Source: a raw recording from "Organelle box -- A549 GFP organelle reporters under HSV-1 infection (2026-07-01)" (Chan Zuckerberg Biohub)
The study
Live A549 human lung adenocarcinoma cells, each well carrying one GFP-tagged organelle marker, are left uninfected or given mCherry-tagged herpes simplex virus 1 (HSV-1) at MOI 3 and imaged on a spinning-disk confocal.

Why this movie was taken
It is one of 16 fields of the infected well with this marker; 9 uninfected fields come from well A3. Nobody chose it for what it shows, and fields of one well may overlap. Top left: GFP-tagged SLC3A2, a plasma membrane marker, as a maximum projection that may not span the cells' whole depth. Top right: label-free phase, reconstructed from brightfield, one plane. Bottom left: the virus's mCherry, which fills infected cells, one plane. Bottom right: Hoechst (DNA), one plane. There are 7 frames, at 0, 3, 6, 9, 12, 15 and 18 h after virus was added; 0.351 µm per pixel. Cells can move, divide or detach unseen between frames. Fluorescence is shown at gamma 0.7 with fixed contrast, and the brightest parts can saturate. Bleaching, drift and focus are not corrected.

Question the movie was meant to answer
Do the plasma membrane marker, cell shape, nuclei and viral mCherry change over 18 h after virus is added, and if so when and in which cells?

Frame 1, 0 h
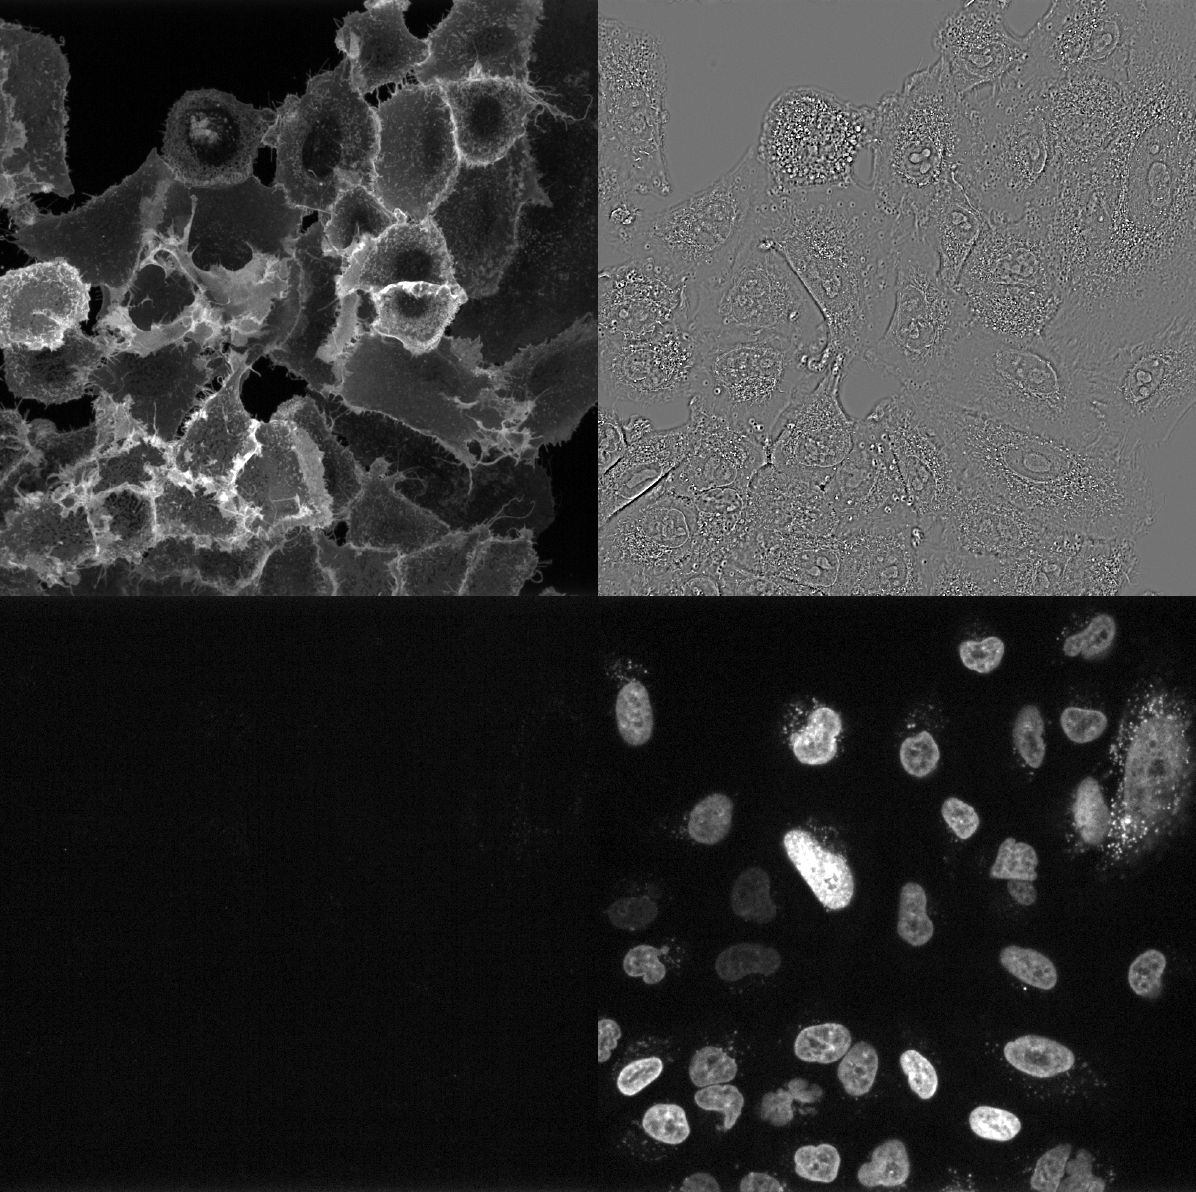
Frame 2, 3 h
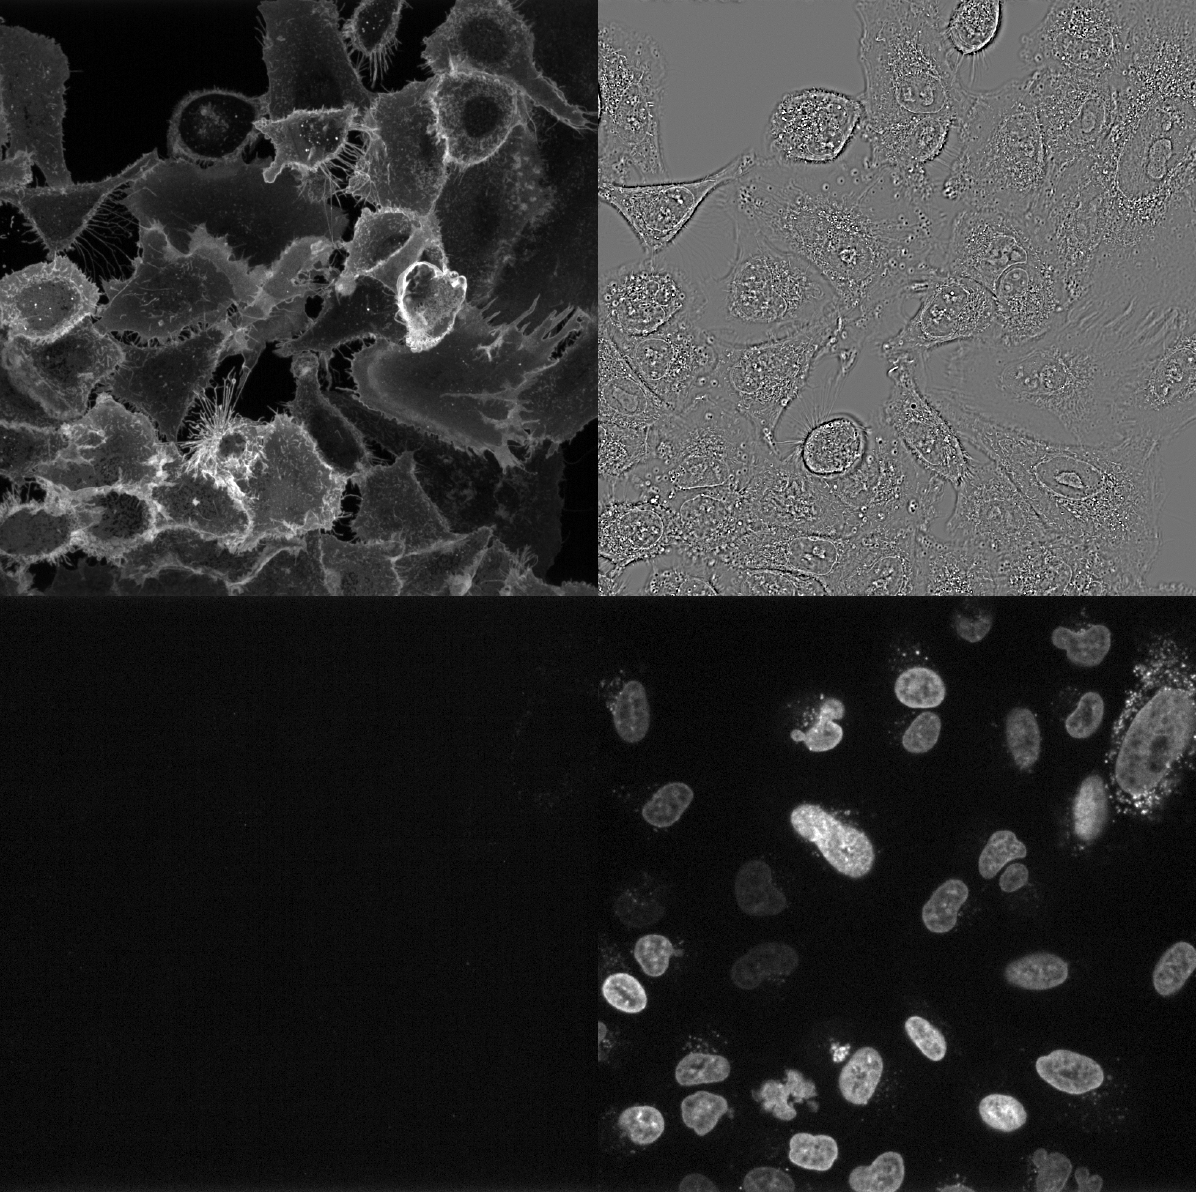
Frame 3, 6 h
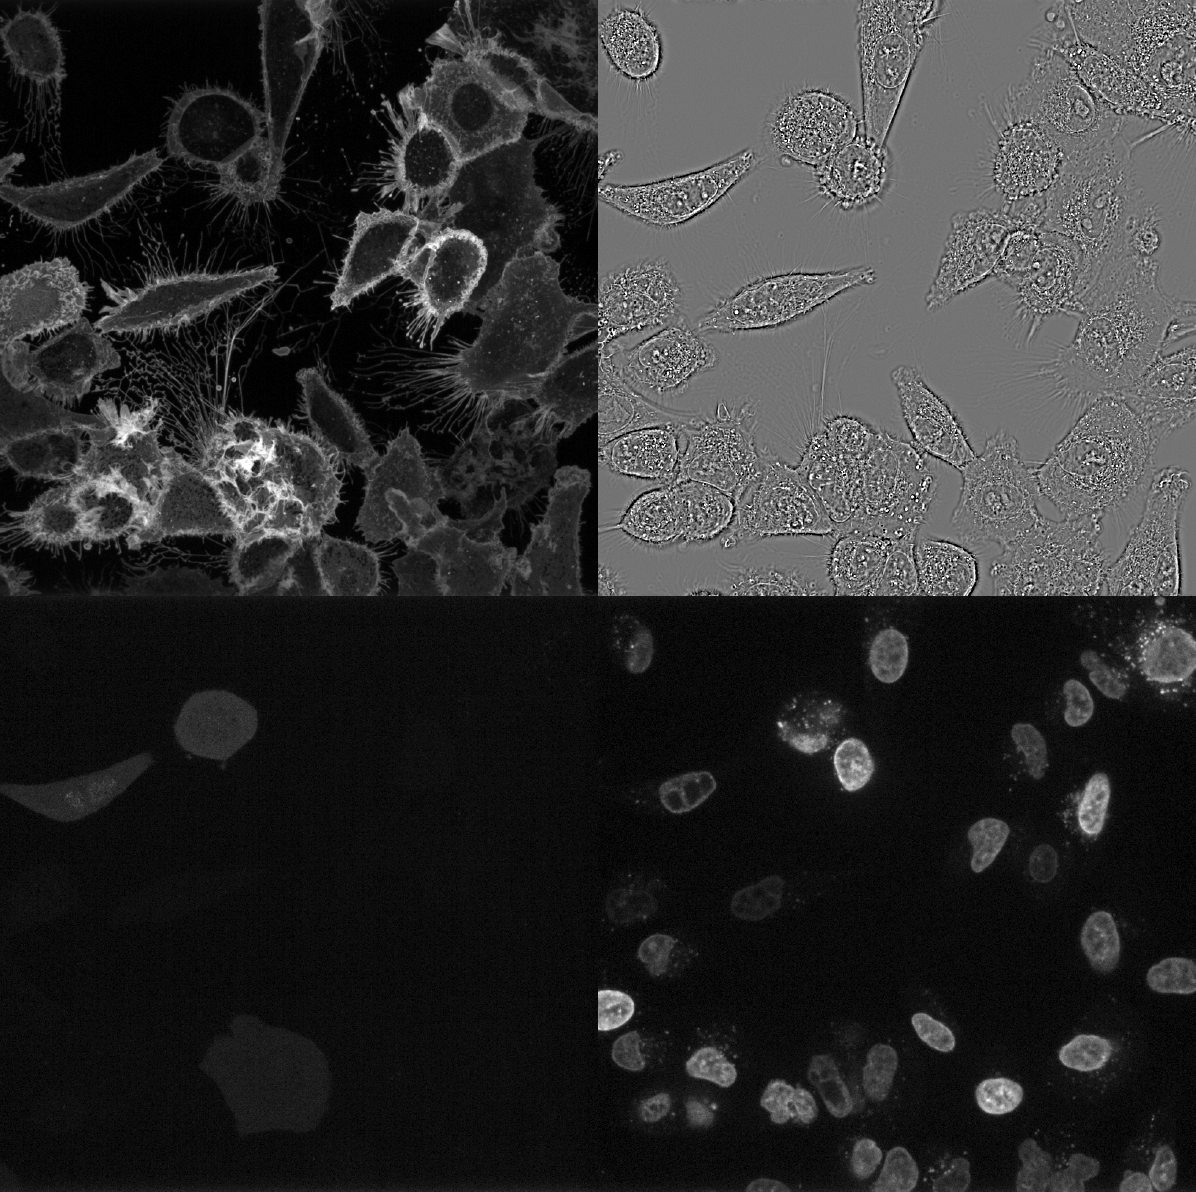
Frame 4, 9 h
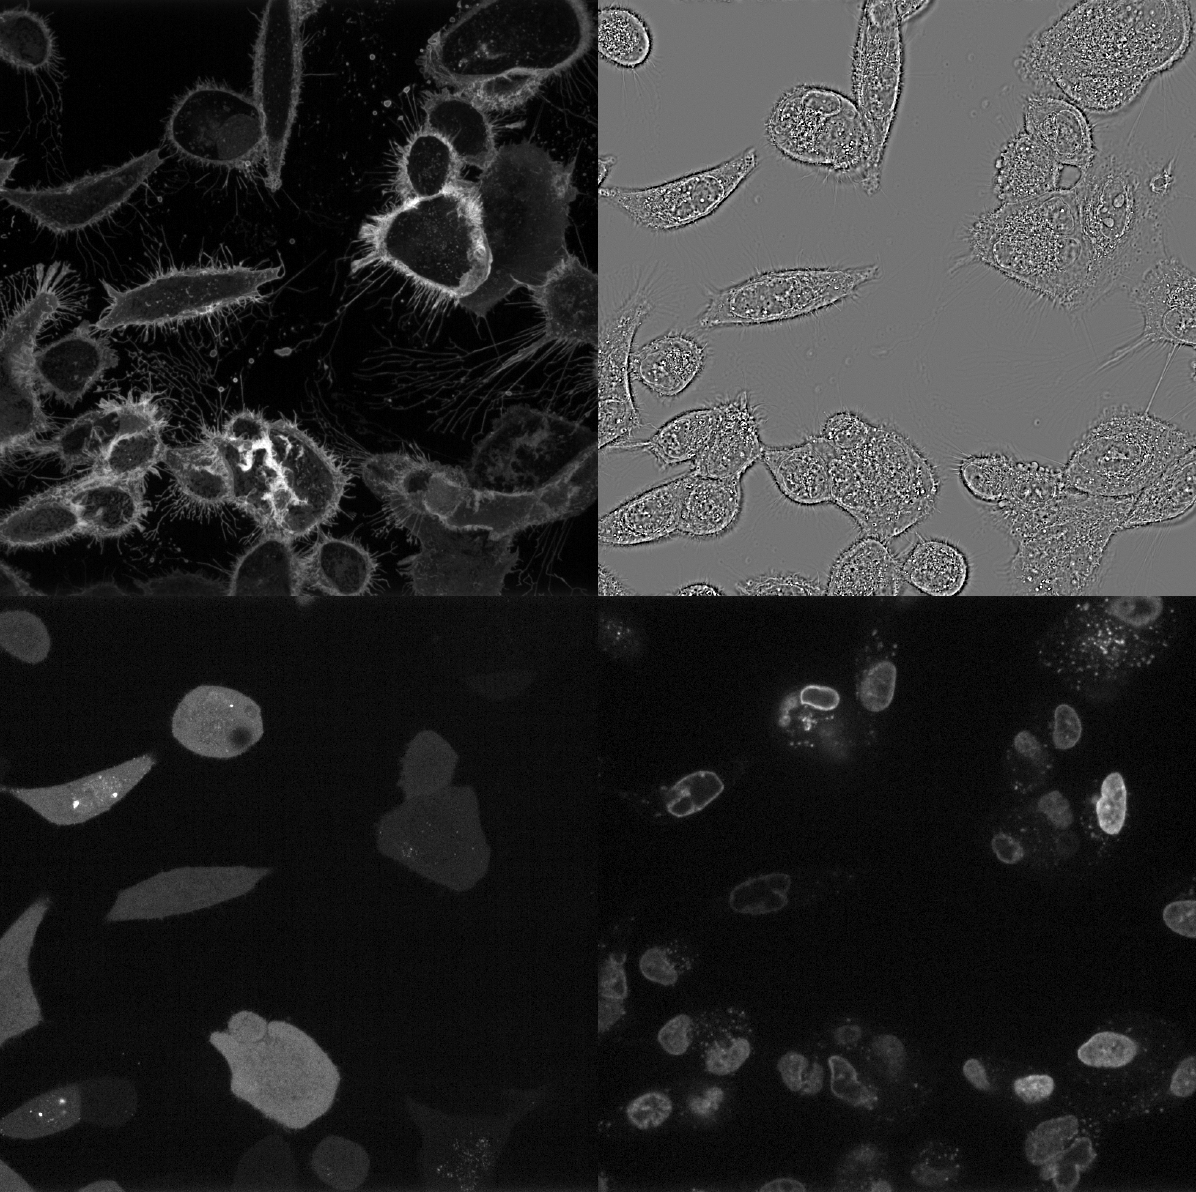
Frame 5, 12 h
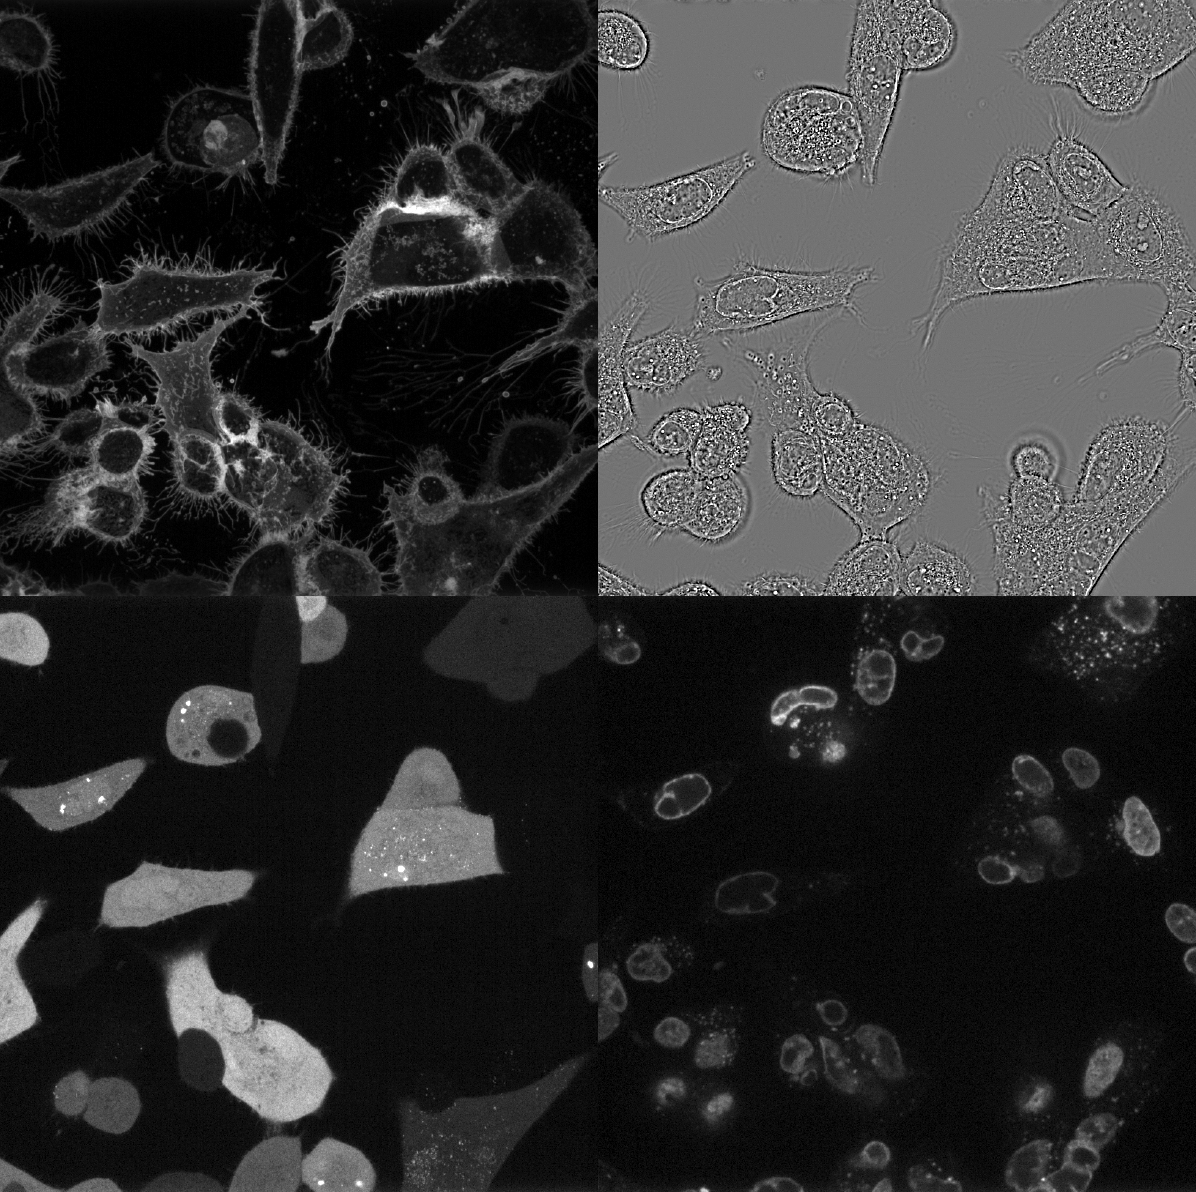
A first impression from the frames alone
The multinucleate bodies arise where SLC3A2 marker is strongest, so the marker may not be neutral for fusion. Seen: the right-hand partners and the lower sheet territory are among the brightest SLC3A2 regions before they appear as shared-cytoplasm bodies. Known: SLC3A2 (CD98 heavy chain) was also named fusion regulatory protein 1 because antibodies to it alter fusion by other viruses, and it binds beta1 integrins. Inference: cells with much tagged SLC3A2 may adhere or fuse more readily. With only two bodies, chance, cell crowding or membrane stacking in the projection could explain the match.

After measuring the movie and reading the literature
Bright membrane marker did not predict cell merging
Two many-nucleus cells in this field formed where the green membrane marker was bright, but only 4 of 8 other such cells from the same herpes-infected well came from brighter-than-average areas, which is what chance gives, although so small a sample could miss a modest effect.

The decisive test, changing SLC3A2 level or comparing lines without the tag, cannot be run here. The test that can be run, whether 0 h marker level predicts merging outside the two bodies that prompted the idea, came out against the claim.

Seen: in this field 2 of 3 multinucleate bodies arose in bright SLC3A2 areas. The lower body is one mCherry-filled territory with two or three nuclei by 6 h; the right body is two separate bright cells at 6 h and one territory with three nuclei at 9 h, of which two could be traced back. Their 0 h ranks are 80 and 86 against a null of 52 (p 0.045, post hoc). The third body, at lower right, ranks 45, and may have been multinucleate from the start.

In two other infected movies of the same well, B_3_8 and B_3_4, I traced seven more bodies. A third, B_3_14, had none clear enough to score. Setting the discovery bodies aside, 4 of 8 lie above their field's median, mean rank 50 against 52 (p 0.62), and adjusting for nuclear density leaves 51 against 52. A dim column and a dim left body in B_3_8 merge (ranks 16 and 27). Pooled nuclei give AUC 0.55 and 0.52.

Some measurements lean the other way. One B_3_4 pair is bright (87), B_3_4 precursors lean bright at 6 h (AUC 0.66, p 0.09), and a stricter list with a wider disk reaches p 0.07, though only with the discovery bodies included; without them p is 0.33. Density and marker were related in the main field at 6 h (rho 0.44). In B_3_8 the precursors at 6 h were dimmer than other cells (AUC 0.21, p 0.003). Eight bodies could reveal only an excess near 19 rank points, so a modest effect is not excluded.

The maximum projection could contribute: folds and overlapping cells brighten the lower sheet. The disk median limits thin edges but not broad overlap. Gamma was inverted before measuring and saturation is small.

Inferred: the match is chance plus projected folds, and the merging is probably virus-driven. That cause was not tested, since uninfected movies lack a cytoplasmic label. Nor is every multinucleate cell viral: a three-nucleus cell in B_3_8 precedes any mCherry.

The record reports nothing on this. The nearest paper opened, PMC5962101, shows host control of HSV-1 syncytia through PTP1B and calls fusion rare; it did not match a search for CD98. Because the association did not repeat, nothing is left as new.

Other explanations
(a) High SLC3A2 promotes fusion or adhesion: about 8%. For: 2 discovery bodies, B_3_4 right edge. Against: the other 8 bodies at the null, dim cells merge. Untested by any change of SLC3A2. (b) Crowding drives the match: about 7%. At 0 h density and marker were unrelated (rho 0.13, 0.08, -0.07), and adjusting for density changed nothing; but at 6 h they were related in the main field (rho 0.44, p 0.003), and precursors were denser in main at 6 h (AUC 0.78, p 0.011; fused nuclei are close by definition) and in B_3_8 at 0 h (0.73, p 0.024), not in B_3_4 at 0 h (0.39). (c) Membrane overlap in the maximum projection alone makes the brightness: about 10%. Folds and ruffles are visible; the disk median, less sensitive to thin edges, still ranks the two bodies 80 and 86, but a median cannot remove broad overlap. (d) Some bodies are multinucleate before infection rather than fused: applies to part of the set. In B_3_8 a rounded cell at 0 h appears, across an unseen 3 h gap, to be followed by a spread three-nucleus cell before any mCherry, which later joins a neighbour; the lower-right main body is similar. Dropping both did not rescue the link (6 bodies, 48 against 53, p 0.70). (e) Stacked cells, not fused: unlikely for the right body, where two outlines become one uniform mCherry territory, but mCherry is one plane.

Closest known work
PMC5962101 (opened, passages read) is the nearest: HSV-1 syncytia in Vero cells scored as 3 or more nuclei per cell; says cell fusion rarely occurs in HSV-1 infection, that syncytial mutations or salubrinal induce it, and that host PTP1B is needed. Same: HSV-1 cell-cell fusion and a host factor. Differs: Vero and other cells, no A549 match in the passages searched, no CD98. PMC8706699 (opened by search only, no match for CD98 or integrin): review of de-envelopment. Not opened, abstracts only: PMC3879186 and PMC3125211 (CD98hc associates with beta integrins, no virus fusion); PMC10892784 (fusogenic gB of HSV-1 ANG). SLC3A2 as fusion regulatory protein 1, and CD98hc in HSV-1 de-envelopment, are remembered leads that searches did not return. Nothing is left as new, because the association did not repeat.

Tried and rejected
Nucleus mask, 25, 40 and 60 px disks, median, mean and 95th percentile; removal of the discovery bodies, of ambiguous bodies, and of both; density adjustment; frame 1 and frame 3. Nothing outside the discovery bodies gave a positive excess with p below 0.09. Saturation small. The 10-body list at 0 h and the 7-body list at 6 h differ, because the B_3_4 left-edge body could not be traced to 0 h and some bodies had already fused by 6 h. Weaknesses: fates assigned by eye, unblinded, over 3 h gaps; some nuclei lie outside the single Hoechst plane; watershed splits lobed nuclei; B_3_14 not scored; 12 infected fields not seen; fields of one well may overlap.

